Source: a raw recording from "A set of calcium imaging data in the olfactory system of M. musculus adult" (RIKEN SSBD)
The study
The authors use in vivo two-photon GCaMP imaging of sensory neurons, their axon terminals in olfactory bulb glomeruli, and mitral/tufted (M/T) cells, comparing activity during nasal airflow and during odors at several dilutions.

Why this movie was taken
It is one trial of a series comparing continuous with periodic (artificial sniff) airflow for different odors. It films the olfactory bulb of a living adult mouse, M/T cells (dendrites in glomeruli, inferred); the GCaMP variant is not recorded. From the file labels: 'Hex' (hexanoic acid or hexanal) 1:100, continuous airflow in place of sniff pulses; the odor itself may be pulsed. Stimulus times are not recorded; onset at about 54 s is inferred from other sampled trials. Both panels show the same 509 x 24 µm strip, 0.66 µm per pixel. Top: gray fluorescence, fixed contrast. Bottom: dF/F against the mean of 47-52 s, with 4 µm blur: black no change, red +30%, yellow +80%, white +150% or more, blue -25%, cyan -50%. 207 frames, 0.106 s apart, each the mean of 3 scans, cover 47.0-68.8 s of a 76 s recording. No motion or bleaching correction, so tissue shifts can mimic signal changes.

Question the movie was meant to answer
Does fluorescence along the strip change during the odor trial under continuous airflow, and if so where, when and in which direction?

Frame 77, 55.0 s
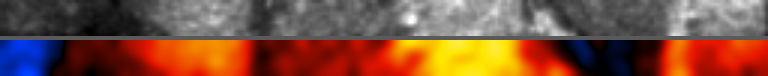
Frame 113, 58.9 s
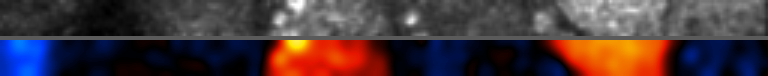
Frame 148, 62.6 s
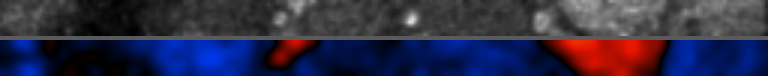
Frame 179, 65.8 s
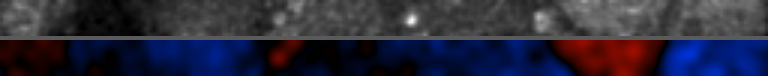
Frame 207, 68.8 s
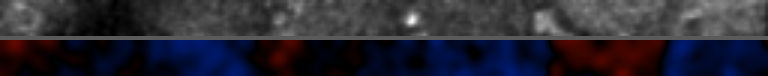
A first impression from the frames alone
One glomerulus is excited anew after the odor rhythm stops, and the rise starts in only part of it. Seen: this region cycles until about 60.2 s and dips below baseline by 61.0 s. It then rises alone to about +35% by 61.6 s and fades over roughly 7 s without the 0.6 s beat. At 61.3 s only its upper part and the side toward the far patch are raised, while the corner nearest the gap is still below baseline; by 61.9 s all of it is raised. During the odor cycles it fills much more evenly (58.9 s). Established: offset and rebound responses are known in juxtaglomerular neurons. Inference: the offset excitation may be initiated by a subset of M/T tufts, for example one tufted cell or external tufted cell, and then spread within the glomerulus. That would be a different entry route from the odor-locked input. Rebound, lingering odor or a change in sniffing remain alternatives.

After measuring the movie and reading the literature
Glomerulus dips after odor, then re-excites
After a pulsed odor ends, one cluster of output-neuron dendrites in a mouse's olfactory bulb drops below its resting level for roughly a second and then brightens again for several seconds, in all four trials with that odor; why is untested.

What came out against the first reading comes first. The rise does not demonstrably begin in a special part of the glomerulus. At frame 136 the upper, far-side part is raised and the gap-side corner is not, and a small lead can be fitted: 49±18 and 45±19 ms under steady air, 21±19 and -2±13 ms under periodic air. But random contiguous splits of the same glomerulus differ as much in 27-53% of draws, in all four trials. The lead is shorter than one frame, and odor pulses rise too fast here to serve as a fair comparison. Starting in a subset of tufts is untested, and spread is not shown.

What stands is the offset sequence, in 4 of 4 Hex trials of one glomerulus in one field. Ten pulses 0.61 s apart drive it strongly. Afterwards it falls to -30 to -45%, then turns up, half-rise about 1.1 to 1.8 s after the last pulse, and averages +27 to +41% while the five other regions measured are below baseline. In the main movie the peak is +73%, twice that first reported. Ethyl hexanoate, 2 trials, gives only a short bump.

The two periodic trials show that airflow went on: the far patch keeps its beat at 27-28%, while this glomerulus drops from about 20% to 1-4%, below all 60 pre-odor windows, and then beats at its old size on a raised level. This is not peculiar to it. Region L loses its beat too, for longer, and S and M1 weaken. Only the overshoot is particular. Under steady air the after-response is mainly tonic, though Hex_5 keeps some fluctuation near the beat frequency.

Could processing have made it? Frames average three scans and dF/F uses a fixed baseline, so timing below 0.1 s is blurred and the blue-to-red crossing exaggerates an uneven start. The dip and rise are present in the gray panel, lateral shift is about 0.3 um, and there are no duplicate frames or saturation in this region. The strip shows one plane of one field; undetected parts of the glomerulus lie outside it.

Cause is untested. I favor suppression and rebound in the bulb (about 50%); sensory-neuron silence and rebound, or lingering odor, remain live. The nearest opened paper, PMC3578271, reports OFF responses in 2% of responding glomerular regions and rebound in inhibited neurons. What is left as new is the excited, suppressed, re-excited order against a persisting airflow rhythm. The likely source paper (Iwata et al. 2017, inferred) could not be read and may plot it. Imaging sensory terminals with an odor sensor would decide.

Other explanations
1) Nose origin: sensory neurons silent or adapted after odor, then rebounding (~25%). For: beat loss in several regions is what missing sensory drive would give. Untested.
2) Lingering or desorbing odor (~20%). For: lasts seconds, G is strongly Hex-driven. Against: a gap below baseline first (4 of 4); M1, equally driven, stays below baseline early (4 of 4). Untested, no odor sensor.
3) Breathing/airflow change (<3%): far-patch beat persists, 2 of 2 periodic trials; not testable in continuous trials.
4) Motion, focus, saturation, duplicate frames (<2%); regions move in opposite directions.
5) For the uneven start: unequal dip and gain crossing the display's zero color at different times, plus ordinary patchiness (~65%); one process with a faster or overshooting rise (~30%); subset initiation then spread, as the reader proposed (~5%).

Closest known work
Nearest: PMC3578271 (opened), juxtaglomerular neurons in vivo: OFF responses in 3% of responding cells and 2% of 91 responding glomerular regions, offset-locked; rebound spiking in 4/7 INHIBITED neurons. Same: offset excitation, also at glomerular level, and rebound after suppression. Left as new: a glomerulus excited by each pulse that then dips and re-excites, with the after-response seen under both steady and periodic airflow.
PMC3610170 (opened): M/T GCaMP2; sniff bursts can produce apparent offset responses. Differs: the far-patch beat is unchanged here.
PMC6175855 (opened): some mitral signals outlast a light stimulus; no rebound in passages read.
PMC7378796 (opened): sniff-locking of OSN and M/T; no offset rebound in passages read.
PMC5719977, PMC11908152, PMC4219419, PMC8474650, PMC7073388, PMC7335155: opened by word search, nothing on offset rebound found.
PMC2786286: not available. Patterson 2013 'odor afterimage': lead from memory, searched, not found.

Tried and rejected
- Spread from one part of the glomerulus: not shown; 0 of 4 trials exceed random contiguous splits, lag sub-frame, maps match.
- A gate unique to G: rejected; L, S and M1 also lose or reduce their beat after odor.
- Random order of subregions between trials: fraction maps correlate 0.53-0.70 among Hex_5, 6, 7 but 0.16-0.55 with Hex_8, so neither fixed nor random is settled.
- Breathing change and drift: rejected.
- First-odor-cycle subregion comparison: threshold picked pre-odor frames in three trials, not used.
- In Hex_6 and Ehx_2 the fixed gap window in a check overlaps the rise, so their gap F values are not used.
- More literature: search quota ended.

